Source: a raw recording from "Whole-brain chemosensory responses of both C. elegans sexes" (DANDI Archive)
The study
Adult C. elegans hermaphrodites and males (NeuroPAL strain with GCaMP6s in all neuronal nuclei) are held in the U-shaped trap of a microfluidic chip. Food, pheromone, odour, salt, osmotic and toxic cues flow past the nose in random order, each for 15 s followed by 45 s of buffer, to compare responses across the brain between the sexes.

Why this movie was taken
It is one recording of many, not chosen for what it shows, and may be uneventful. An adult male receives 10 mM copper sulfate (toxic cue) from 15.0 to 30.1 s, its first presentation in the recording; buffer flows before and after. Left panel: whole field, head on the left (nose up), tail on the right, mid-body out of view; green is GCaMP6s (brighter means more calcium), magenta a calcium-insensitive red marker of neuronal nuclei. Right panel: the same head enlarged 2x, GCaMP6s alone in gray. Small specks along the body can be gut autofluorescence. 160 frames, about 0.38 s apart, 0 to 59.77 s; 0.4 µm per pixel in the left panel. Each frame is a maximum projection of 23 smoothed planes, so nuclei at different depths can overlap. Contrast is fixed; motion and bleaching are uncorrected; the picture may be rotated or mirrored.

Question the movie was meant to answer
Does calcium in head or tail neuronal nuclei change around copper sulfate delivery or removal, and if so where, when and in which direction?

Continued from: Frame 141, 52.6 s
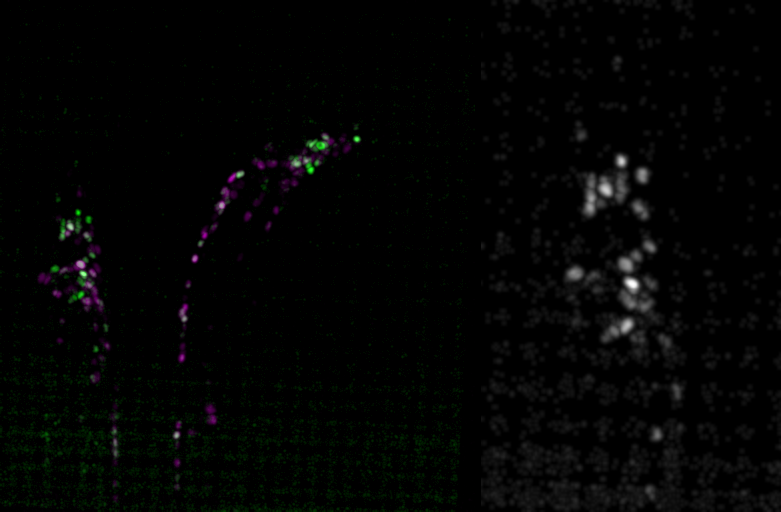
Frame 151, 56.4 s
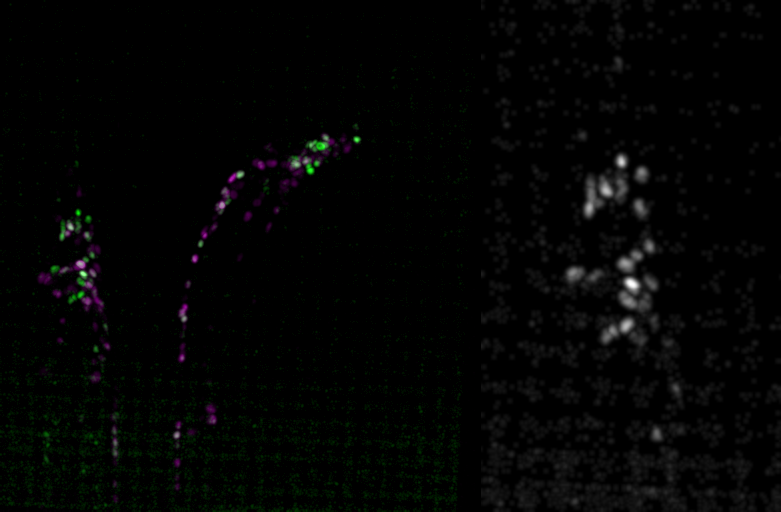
The male's nervous system shows only small, local changes in GCaMP6s signal 26 s after copper removal. The clearest is in a faint neuron beside the isolated lateral nucleus of the middle head cluster, which has been more distinct since about 53 s and shows well at 56.4 s. Its red marker rose beforehand and stays well above its level of a few seconds earlier, so displacement explains this better than a burst of activity. The small neuron beside the dominant nucleus, dim at 52.6 s, is distinct again by 53.8 s and remains above its early level, also with a raised red marker.

The first dim anterior cord nucleus is faint at 56.4 s, but it was at its usual level a frame earlier, and the second holds within its usual range. The compact cord nucleus behind them dips and recovers. A fall in motor neuron calcium is therefore not supported.

The dominant and rear-cluster nuclei, the anterior group and the tail-tip nucleus hold roughly steady. With changes this weak and late, and shared by a marker that does not sense calcium, nothing ties them to copper or indicates a command-state switch.

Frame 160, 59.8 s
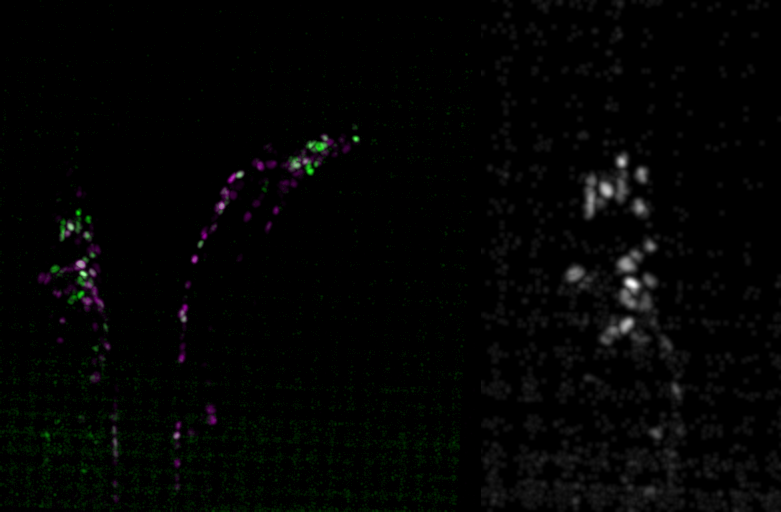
The male's nervous system ends the recording with the same neurons dominating as at the start and no calcium change that can be tied to copper, nearly 30 s after its removal. The first anterior cord nucleus, faint at 56.4 s, is back at its usual level within a frame and brightest at 59.0 s, so motor neuron calcium was not falling there. The compact cord nucleus farther back dims slightly by 59.8 s, and the faint neuron beside the isolated lateral nucleus of the middle cluster fades together with its red marker, as expected if it has moved out of view again.

The dominant nucleus, the bright rear-cluster nucleus, the anterior group and the tail-tip nucleus hold their GCaMP6s signals apart from a slow dimming of about a tenth, which fits bleaching. This first copper pulse therefore produced no clear response in head or tail to delivery or removal. A sustained change of roughly 30% should have stood out in most resolvable nuclei, so any response was smaller, briefer, saturated or hidden by overlap, or copper reached the nose poorly. This does not show that the male failed to sense copper. Traces from individual identified neurons would be needed to decide.

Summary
In C. elegans, chemosensory neurons at the nose detect repellents such as copper and pass signals through interneurons to motor circuits. GCaMP6s reports the resulting calcium in neuronal nuclei. This male spent the first 15 s in buffer with one dominant nucleus in the middle head cluster, a bright anterior group, a bright rear-cluster nucleus and strong tail ganglia. Copper (15.0 to 30.1 s) did not visibly disrupt this pattern, and neither did nearly 30 s of buffer afterward. What changed was mostly position. The switch jolted the body at 15.4 to 15.8 s and nudged the head about 0.1 µm sideways until flow switched back. The head slowly turned, so some nuclei faded and others emerged in both GCaMP6s and the calcium-insensitive red marker. The posterior body moved repeatedly, first in buffer, making cord nuclei near the tail ganglia brighten around 3, 15, 26 and 45 s, and others around 36 to 40 s. The rise in one anterior cord nucleus at 38.7 s collapsed within a frame. No coordinated switch suggested a change in command state, and the same neurons dominated at 59.8 s as at 0.0 s.

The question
No head or tail nucleus shows a clear calcium change, in either direction, timed to copper delivery or removal. The movie answers only partly: a sustained change of about 30% should have been visible in most resolvable nuclei, but weak, brief or hidden responses are not excluded. Frames at 15.8, 18.8, 22.6 and 30.1 s cover delivery; 34.2 to 44.4 s cover removal. The posterior cord rise at 37.2 and 38.7 s follows removal, but the red marker rises with it where it is not saturated. Clipping in the dominant nucleus and two tail nuclei, overlap, bleaching of about a tenth and noise limit the test. The jolt at 15.4 s and the head's return by 30.8 s show that flow changed, as in a plain-buffer switch in another worm, but not that copper reached the cilia. Absence of a visible response is not evidence of absent sensation.

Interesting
First, a small neuron beside the dominant nucleus gains over half its signal by 52.6 s, while the dim nucleus behind the rear-cluster cell loses more than half, starting before copper. The red marker changes in the same direction in both, so a slow turn of the head is the likely cause. Three-dimensional tracking, with GCaMP6s normalized to the red marker, would show whether any calcium change remains.

Second, a posterior cord nucleus ahead of the tail ganglia brightens four times, the first three about 11 s apart, with its red marker, while marker-only nuclei nearby vanish. Recurrent contraction of posterior or tail muscles is a possible cause, and its independence of copper is fairly clear because it began in buffer. Imaging muscle calcium, or repeating with muscles paralysed, would test this.

Third, several tail nuclei stay bright while many cord nuclei show mainly the red marker. This contrast is clear, but its cause is not: tail neurons may have higher resting calcium or simply more GCaMP6s. Measuring indicator level independently, or silencing identified tail neurons, could decide.

